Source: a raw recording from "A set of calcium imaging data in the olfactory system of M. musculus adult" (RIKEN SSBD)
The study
In vivo two-photon GCaMP imaging of the adult mouse olfactory system, from sensory neuron cell bodies and their axon terminals to mitral/tufted cells, comparing activity during nasal airflow and during odors at several dilutions.

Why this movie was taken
It is one of many trials, not selected for its content. It shows the olfactory bulb of a living, tracheotomized mouse; GCaMP3 (brighter when calcium rises) is in mitral/tufted cells, and the structures are inferred to be dendrites in glomeruli. Odor: valeraldehyde 1:100 (inferred from the label), 12 s, onset inferred at about 55 s, so nominally to about 67 s. Artificial sniffing, one cycle per 0.6 s (inferred); no stimulus or breathing trace exists. Both panels show the same 286 x 24 µm strip, 0.66 µm per pixel (enlarged 3x). Top: fluorescence, gray. Bottom: dF/F against the 48-53 s mean, 4 µm blur: black no change; red +30%, yellow +80%, white +150% or more; blue -25%, cyan -50%. Frames are 0.096 s apart, each the mean of 3 scans, from 48.0 to 75.9 s of an 81 s recording. No motion or bleaching correction; detector offset not subtracted.

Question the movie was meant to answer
Does mitral/tufted cell calcium change around the odor period, and if so where, when and in which direction?

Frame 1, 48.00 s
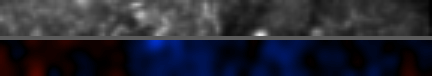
Mitral and tufted cells are the bulb's output neurons. Each typically sends one apical dendrite into a single glomerulus, where it branches into a tuft and receives glutamate from the axons of sensory neurons sharing one odorant receptor. Periglomerular and short-axon cells shape that input through inhibition, so a glomerulus's output can rise or fall during an odor. Calcium enters the dendrites through synaptic receptors and voltage-gated channels, and GCaMP3 reports it with a lag of tenths of a second. Because the trachea is bypassed, artificial sniffing moves air through the nose; airflow alone can drive sensory neurons, some of which are mechanosensitive. The test is whether valeraldehyde, nominally about 7 s away, adds to or suppresses that ongoing activity.

For now the system is at pre-odor rest. The mottled, bright neuropil is probably dendritic tufts of one or more glomeruli, bordering a darker gap and dimmer neuropil beyond; the compact bright spot may be a thick dendrite or small soma. Calcium sits near its baseline mean, slightly high at one end of the strip and modestly low through the middle. These shared departures span tens of micrometres, so they could reflect glomerulus-wide sniff-locked fluctuation, but one frame cannot separate that from noise or movement.

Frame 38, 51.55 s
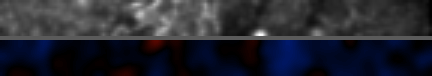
The dim neuropil beside the compact bright spot shows a brief calcium rise before any odor. A patch about 30 µm wide, bounded by darker gaps, goes from slightly below its mean at 48.0 s to a crest near +20% at 48.8-49.0 s and is back below its mean by 49.3 s. Its tissue brightens as a whole within fixed borders, which favours calcium over movement. This is probably a shared dendritic compartment, perhaps part of a glomerular tuft, where a burst briefly opened calcium channels. It occurs once while sniffs recur every 0.6 s, so it looks spontaneous rather than driven by every airflow cycle. The patch's later low reading is not good evidence of inhibition, because the baseline mean includes this transient.

The neuropil beyond the patch does something different: its calcium ripples by only about 3-4% either side of its mean, but regularly, with crests near 48.67, 49.34, 49.92, 50.59 and 51.16 s. That 0.6 s spacing matches the artificial sniff, so airflow alone probably gives these dendrites a weak rhythmic drive. Any odor response must exceed or outlast both kinds of ongoing activity.

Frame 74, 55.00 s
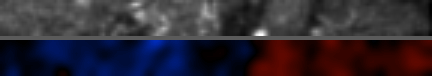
The dim neuropil stays close to rest until the nominal odor onset, when its calcium edges up together. The neuropil beyond the dark border keeps its weak sniff-paced ripple, cresting at +5-8% near 53.56, 54.04 and 54.71 s, while the patch that fired at 48.6 s wavers irregularly. By 55.0 s both sit about 8-10% above their means over about 110 µm. This rise falls where a trough would be expected, so it could be the first odor-driven calcium, but it is no larger than the preceding ripples, and GCaMP3's lag and odor travel time make that early unless the inferred onset is late. Persistence is the test.

The mottled neuropil dips by about 5-10% instead. It had already dipped by 53.9 s, swung to about +5-10% at 54.2 s and dipped again, so this is ongoing fluctuation and not evidence of odor-evoked inhibition. The compact bright spot reads high from about 53.3 s because the tissue slides by a few tenths of a micrometre near 53 s and the spot is cut by the strip's edge. A small displacement like this could add to the mottled neuropil's wavering too.

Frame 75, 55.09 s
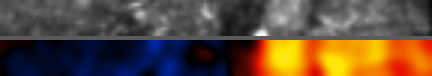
The dim neuropil now fires a strong, synchronous calcium burst, the first activity here clearly larger than the pre-odor transient. In one 0.1 s frame, the patch that fired at 48.6 s climbs from about +15% to roughly +80%, and the neuropil beyond its darker border reaches about +50-80%, with a weaker rise in the border itself. Such a fast, shared rise suggests many mitral/tufted dendrites depolarizing together, opening voltage-gated calcium channels. Sensory input probably triggers it; in other work, gap junctions and glutamate spillover help synchronize tufts within a glomerulus. Whether this is one glomerulus or two is unclear.

The small rise at 55.0 s now looks like the foot of this burst. The tissue brightens within its existing borders, which makes tilt or refocusing an unlikely cause. The mottled neuropil stays slightly low, its dip not deepening, so activation is local and shows no matching new inhibition. Timing and size favour odor, though one strong sniff remains possible until persistence is seen.

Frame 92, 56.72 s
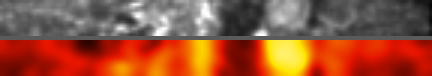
The odor-period response has outlasted a single sniff and has recruited the mottled neuropil too. By 55.38 s the patch that fired at 48.6 s exceeds +150% and stays at or near that level for more than a second, with only a shallow dip at 56.25 s, before falling to roughly +100-110% by 56.72 s. Beyond its darker border, the neuropil crests at about +120-130% at 55.29 s, recovers fully to a second crest at 55.77 s, reaches only about +90% at 56.34 s and is near +35-40% at 56.72 s. Crests 0.5-0.6 s apart suggest that sensory input arrives with each artificial sniff, while the patch holds most of its calcium between cycles. The smaller third crest could reflect receptor adaptation or periglomerular inhibition.

The mottled neuropil joins about 0.2 s later, passing its mean by 55.29 s, and its bright process reaches about +65-70% at 56.63 s. It ripples at the same 0.6 s rhythm, but its crests at 55.57, 56.05 and 56.63 s each trail the far neuropil's by nearly 0.3 s. A delay present from the first sniff probably reflects later sensory drive or slower escape from local inhibition; in other bulb recordings, glomeruli differ in the latency of their sniff-locked input, though mostly by less than this [PMC8059884]. Tissue shifts per sniff are only about 0.1 µm, too small to explain the ripples easily. These distinct time courses suggest separate glomerular groups.

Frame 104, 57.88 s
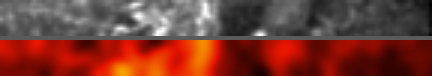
The strongly driven patch is losing its calcium although the odor should nominally stay on for another nine seconds. It falls from about +100% to +26%, but in steps: it partly refills at 57.01 s to about +100% and at 57.59 s to about +50%, dropping steeply in between. Sensory input to its dendrites has probably weakened through receptor adaptation or presynaptic inhibition by periglomerular cells, though calcium cannot tell these apart. The patch no longer holds its calcium between sniffs, which exposes the same 0.6 s rhythm as its neighbour. Its earlier plateau may have been near-continuous drive or partial GCaMP3 saturation.

The far neuropil still pulses, cresting at about +60% at 57.01 s and +45% at 57.59 s, and is back near +15% at 57.88 s. This again fits sniff-paced input, with a smaller response per cycle.

The mottled neuropil crests at about 57.20 and 57.78 s, some 0.2 s after the far neuropil, while its bright process stays between about +40% and +60%. Output that is delayed on each sniff and outlasts the patch's peak supports separate glomerular groups with different adaptation.

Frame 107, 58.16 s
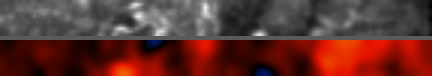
The far neuropil fires again, so its dendrites are still responding. Its calcium falls to about +8% at 57.97 s, begins to rise along the branched process beside the dark border at 58.07 s, then jumps to about +30-45% across most of the region by 58.16 s. Coming about 0.6 s after the previous crest, this fits another sniff delivering synchronous sensory input. Its low calcium at 57.88 s was therefore close to a trough between pulses.

The patch across the border barely answers: it drops from about +26% to +6% at 58.07 s and has edged up only to about +11% by 58.16 s. Its drive is now much weaker than its neighbour's, which favours separate glomeruli.

The mottled neuropil loses calcium steadily, leaving its brightest processes at roughly +20-40%. Its decline starts while the far neuropil is also falling, so opposed tilt alone cannot explain it; calcium clearance before its own, later sniff response could.

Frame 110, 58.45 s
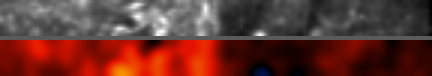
The two ends of the strip now trade places: the far neuropil clears its calcium while the mottled neuropil refills. The far dendrites fall from about +35% to +12% in 0.3 s, so that pulse was brief, as expected if sensory input stops between sniffs and pumps and buffers remove calcium. The fall is slower than the tenth-of-a-second scale implied for purified GCaMP3 at body temperature [PMC4630588], so it needs no movement to explain it.

The mottled neuropil starts rising at 58.26 s, climbs mainly by 58.35 s, then levels off, with its brightest processes at about +35-50%. The decline at 58.16 s was thus a trough between sniffs rather than weakening input. Its rise trails the far neuropil's by 0.2-0.3 s, nearly half a cycle, and gains a similar 13-16 points in bright processes and in plain neuropil alike. Such an even gain over more than 100 µm favours calcium over displaced outlines, so its sensory input or release from local inhibition is probably timed later.

The formerly strongest patch adds only a small crest, to about +16% at 58.26 s, a tenth of a second after its neighbour, before drifting to about +4%. Its drive has waned but has not yet vanished.

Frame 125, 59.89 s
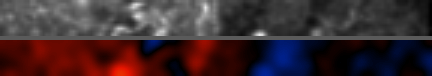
The odor-evoked output is running down, although the odor should nominally last until about 67 s. The far neuropil still pulses roughly every 0.6 s, but its crests shrink from about +35% at 58.16 s to +23% at 58.74 s and +13% at 59.41 s, with troughs now slightly below baseline. Smaller crests support weakening drive, probably through receptor adaptation or presynaptic inhibition.

The patch that responded most strongly sinks from about +4% to -11%, with only traces of a sniff-paced step near 58.8 and 59.4 s. Local inhibition, a post-burst hyperpolarization or lost tonic input could quiet its dendrites; its baseline mean includes the 48.6 s transient, but that was brief.

The mottled neuropil keeps swinging strongly, its brightest process between roughly +50% and +26%, with crests at about 59.0 and 59.7 s that again trail the far neuropil's by 0.3 s. The tissue shifts only about 0.1 µm per sniff, and plain neuropil swings along with the bright processes, so this is mostly calcium, although a narrow gap that reads negative shows some local displacement. These dendrites therefore still follow each sniff of odor while their neighbours fall silent.

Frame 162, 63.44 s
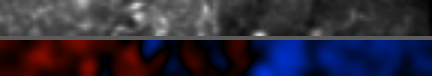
The two halves of the field now part: the mottled neuropil goes on firing with every sniff, while the dim neuropil sinks below its pre-odor calcium within the nominal odor period. The mottled neuropil crests every 0.6 s, near 60.3, 60.9, 61.4, 62.0, 62.6 and 63.2 s, swinging about 15 points from trough to crest. Its mean eases only slowly, to about +5-10%, and the troughs nearest the dim neuropil dip just below baseline. Sensory input therefore still reaches these dendrites each cycle, so adaptation here has lowered the response without abolishing it.

The formerly strongest patch sinks from about -11% to -17%. The far neuropil moves from around baseline to about -10%, and its sniff ripple shrinks to 2-3% either side, no more than before the odor. The patch's 48.6 s burst was too brief to raise its baseline mean this much. Periglomerular or short-axon inhibition could reduce resting activity, but so could loss of input: in other work, suppressed mitral/tufted calcium was nearly always matched by suppressed glutamate input [PMC8059884], and habituation to prolonged odor reflected reduced sensory input [PMC4585128]. Bleaching or slow focus drift could also contribute; recovery after odor offset would argue against bleaching.

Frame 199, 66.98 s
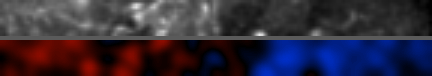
The output neurons stay divided to the end of the nominal odor period: mottled dendrites still respond to every sniff, while the dim neuropil stays below its pre-odor calcium. The mottled neuropil crests near 63.8, 64.4, 65.1, 65.6, 66.2 and 66.8 s, mostly at about +10-20%, and returns close to baseline between crests. Its mean barely changes, so its early run-down has given way to a steady per-sniff response, as expected if receptor adaptation has reached equilibrium with continuing odor. Crest heights vary from sniff to sniff without a trend that would suggest renewed excitation.

The formerly strongest patch holds near -15 to -17%, and the far neuropil slips from about -10% to -13%, its ripple now only 1-2% either side. This low level is continuous, not a run of troughs. It fits a sustained loss of tonic activity, through local inhibition or reduced airflow-driven input, better than steadily progressing bleaching, although slow focus drift could still lower the signal. Recovery or rebound after odor offset remains the test for suppression.

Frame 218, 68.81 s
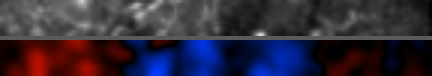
The field reverses roles just after the nominal odor offset. The mottled neuropil, which had crested with each sniff through 66.8 s, gives only a feeble crest near 67.4 s and then loses its regular pulses, although the nasal airflow presumably continues. This is the clearest sign that odor has left its receptors, and it shows that those pulses depended on odor rather than on breathing movement. Its inner part, nearest the dim neuropil, then sinks to about -10 to -17% by 68.3 s, perhaps because inhibition outlasts excitation or tonic input is lost, though a slow focus change could contribute. Its outer part dips near baseline at 67.2 s and climbs to about +19% at 68.5 s, so the two parts no longer share one drive.

The far neuropil begins to respond again. Its dendrites sit near -11% until 67.65 s, rise to about +6% at 67.85 s, dip, reach roughly +30-35% along the branched process at 68.42 s, then fall back to about +3% by 68.81 s. The 0.6 s spacing and growing crests suggest sniff-driven input is regaining strength, as odor-evoked inhibition lifts or receptors recover from adaptation. Bleaching cannot explain this recovery.

The formerly strongest patch hardly joins in and stays near -15 to -18%.

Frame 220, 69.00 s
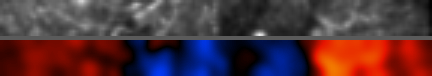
The far neuropil fires its strongest post-odor burst so far, so its dendrites are regaining output beyond a simple return to rest. Calcium starts near baseline, rises first to about +15% beside the dark border at 68.90 s, then reaches roughly +40-50% over most of that region at 69.00 s and about +20% in the outermost neuropil. The branched process brightens in place, favouring calcium entry over movement. Coming about one sniff after the last crest, this probably reflects renewed synchronous sensory input. It is many times larger than the weak sniff-paced ripple there before the odor, so rebound from inhibition or residual odor are possible, as well as recovery from adaptation.

The formerly strongest patch stays mostly near -12 to -15%; only a small part touches baseline, within flicker. Its drive therefore remains largely uncoupled from its neighbour's.

The outer mottled neuropil stays flat at about +13-14% as the far neuropil surges, so it does not take part in this burst; its inner part remains near -12%, with its bright process lower still.

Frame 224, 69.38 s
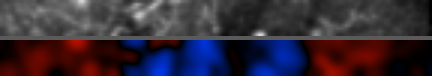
The far neuropil is clearing the calcium from its post-odor burst, so this was another brief pulse. Its dendrites crest at about +45% at 69.09 s, then fall steadily to roughly +12% near the dark border by 69.38 s, while the outermost neuropil, which rose less, is already back at baseline. The branched process dims in place, which fits synchronous sensory input stopping between sniffs while buffers and pumps remove the calcium. Halving in about 0.2 s is not far from GCaMP3's own decay, so the true firing probably ended sooner than the signal, and its shape cannot show whether inhibition helped to end it.

The outer mottled neuropil stays near +10-15% throughout, with only flicker. Such a large swing without an opposite one there makes whole-strip tilt an unlikely source of this pulse.

The formerly strongest patch and the inner mottled neuropil remain about 10-15% below baseline. Their histories differ: the patch was already low during the odor, whereas the inner mottled neuropil fell only once its odor-period pulses had stopped. One common focus drift fits these separate onsets poorly, though it is not excluded.

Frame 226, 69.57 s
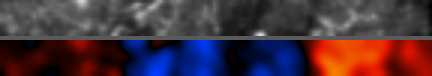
The far neuropil fires again one sniff after its last burst, so its output after the odor is a repeating train. Calcium first edges up along the branched process at 69.48 s, to about +15%, then jumps to roughly +40-55% across most of the region by 69.57 s, about 0.6 s after the 69.00 s burst. Crests have followed at this spacing since 67.85 s, which fits each sniff again delivering synchronous sensory input to these dendrites.

The outermost neuropil joins in, going from baseline to about +20%, as it did on the two previous pulses, so the same dendritic field of roughly 75 µm is recruited each time. The branched process brightens in place, as calcium entry predicts.

The formerly strongest patch and the inner mottled neuropil stay about 10-15% below baseline, and the outer mottled neuropil eases only slightly. This sniff-locked drive therefore still stops largely at the dark border, supporting a separate glomerulus. Recovery from adaptation, released inhibition and lingering odor remain indistinguishable.

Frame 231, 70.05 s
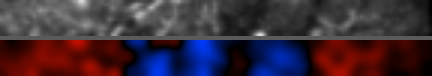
The far neuropil completes another brief pulse, so each burst is still switched off before the next sniff. Its dendrites gain slightly more calcium to crest at about +50-65% at 69.67 s, roughly 0.6 s after the last crest and a little higher, then fall to about +15-20% by 70.05 s. The loss is steepest between 69.76 and 69.96 s and then slows, as expected if sensory input stops and pumps and buffers clear the calcium. The outermost neuropil crests at the same moment and returns almost to baseline, so it is probably driven by the same input but empties further.

The outer mottled neuropil creeps up from about +5-10% to +15-20% as the far dendrites empty. This weak opposite swing could be differently timed sniff input, but fine processes also shift slightly in outline, so displacement may contribute.

The formerly strongest patch and the inner mottled neuropil stay about 10-20% below baseline, with no sign of recovery.

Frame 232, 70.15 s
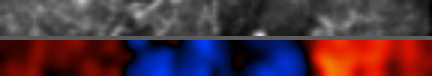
The far neuropil fires the next burst of its post-odor train, so sniff-paced drive to these dendrites continues about three seconds after the nominal odor offset. Within 0.1 s, its calcium jumps from about +15% to +35-40%, and to about +50% beside the dark border. The jump comes about 0.6 s after the last one, and the branched process brightens in place. A rise this fast across roughly 75 µm suggests that synchronous sensory input depolarizes many dendrites together and opens voltage-gated calcium channels.

The outermost neuropil climbs from about +5% to +20%, as on every pulse since 68.4 s, so near and outer dendrites share one drive of different strength. The size is similar to the previous burst at the same point in its upstroke, which suggests the recovery is levelling off, though this is not yet known to be the crest.

The outer mottled neuropil eases by only about three points, within its flicker, so it shows no clear answer to this sniff. The formerly strongest patch and the inner mottled neuropil stay about 12-15% below baseline, still largely uncoupled from this drive.

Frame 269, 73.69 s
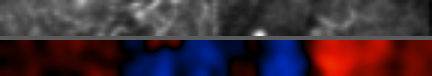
The far neuropil settles into a sustained train, firing on every sniff through nearly seven seconds after the nominal odor offset. Its crests come about every 0.6 s, at 70.24, 70.82, 71.49, 72.06, 72.74 and 73.31 s, and stay near +50-60% beside the dark border, while the troughs climb from about +15% to +20-25%. Even crests mean the recovery has reached a plateau: each sniff brings similar synchronous input, with no clear adaptation yet. The rising troughs suggest that calcium is not fully cleared before the next burst, or that some firing continues between sniffs. The outermost neuropil follows at about half the size. The lower value at 73.69 s is simply the start of the next upstroke.

The outer mottled neuropil wanders slowly instead, up to about +15% near 72.7 s and down to about +5% by 73.69 s, with no steady sniff rhythm. Its odor-period pulses have not returned, so the drive that revived the far neuropil does not reach it.

The formerly strongest patch stays near -14%, while the inner mottled neuropil recovers slightly, from about -12% to between -3% and -8%. Lasting inhibition, lost tonic input and slow focus drift remain unresolved there.

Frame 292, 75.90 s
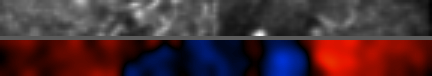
The far neuropil is still firing sniff by sniff seven to nine seconds after the nominal odor offset, but its pulses have begun to shrink. Beside the dark border its dendrites crest at about +50% at 73.89 s and then only about +43% at 74.46 and 75.13 s, with a final crest near 75.7 s that is no higher; troughs fall back to about +20%. The outermost neuropil declines in step, from crests near +28% to about +20%. Crests about 0.6 s apart fit continued synchronous sensory input, and their slow decline suggests that the post-odor excitability is fading, as lingering odor washing out or a recovering inhibitory balance would predict. It remains far above the weak airflow ripple seen before the odor, so this is an afterlife of many seconds and not a brief rebound.

The outer mottled neuropil wanders between about -2% and +10% without a steady sniff rhythm, so its dendrites are close to rest.

The formerly strongest patch stays near -15% and the inner mottled neuropil modestly low, at about -5%. Without recovery in the patch, lasting inhibition, lost tonic drive and focus drift remain unresolved within this recording.

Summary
Mitral/tufted dendrites receive odor-driven input within glomeruli, where local inhibition shapes their output; GCaMP3 reports their calcium with a short lag. Before the odor, the far neuropil rippled by about 3-4% every 0.6 s, probably driven by airflow, and a dim patch burst once, at 48.6 s. At 55.09 s the patch and the far neuropil rose together. The patch exceeded +150% and held for more than a second, while the far neuropil pulsed with each sniff. The mottled neuropil followed about 0.2 s later, and its sniff pulses kept trailing the far neuropil's by 0.2-0.3 s. The dim neuropil fell silent and sank to about -10 to -17% by 60-63 s, whereas the mottled neuropil went on pulsing until 66.8 s. Roles then reversed: the mottled pulses stopped, and from 67.85 s the far neuropil regained sniff pulses, cresting at +50-60% from about 69.7 s and beginning to shrink after 74 s. The patch stayed near -15%. These contrasting histories suggest separate glomerular groups.

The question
Largely answered. Calcium rises from 55.09 s in the patch and far neuropil and from about 55.3 s in the mottled neuropil; frames at 55.09-57.88 s show this best. It falls below baseline in the dim neuropil from about 60 s (63.44 s), and after the odor in the inner mottled neuropil (69.00 s). Only the far neuropil rises again, from 67.85 s (69.57 s). The mottled pulses start and stop about 12 s apart, matching the nominal odor. The increases are convincing because tissue brightens within fixed borders. The decreases are more secure than one trial suggests: three other trials of this odor and field repeat them, and the patch's resting brightness does not fall from trial to trial, which argues against permanent bleaching. A focus change recurring in every trial is not excluded. Odor and sniff timing are inferred and no air-only control was seen, so valeraldehyde as the cause is likely but not proven.

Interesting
First, the far neuropil pulses many times more strongly after the odor than before it, in all four trials. This could mean released inhibition, recovery from adaptation as lingering odor thins out, or heightened airflow sensitivity. I am confident of the pulses, unsure of the cause. Recording breathing and odor concentration, with air-only trials and lower doses, would test it.

Second, the patch and far neuropil start together, but the patch holds a plateau while its neighbour pulses, then stays almost silent during the later train. They may be separate glomeruli with different receptor affinity or inhibition. I am fairly confident of the decoupling; indicator saturation could exaggerate the plateau. Lower odor doses and glomerular mapping would help.

Third, the mottled neuropil's pulses trail the far neuropil's by 0.2-0.3 s on each sniff and exist almost only during the odor. I am fairly confident that this is delayed calcium and not movement, because the tissue shifts only about 0.1 µm per sniff and the same lag recurs in the other trials. The delay could arise in the sensory input or in local inhibition. Imaging sensory axon terminals in the same glomeruli, while varying the sniff rate, would separate these.

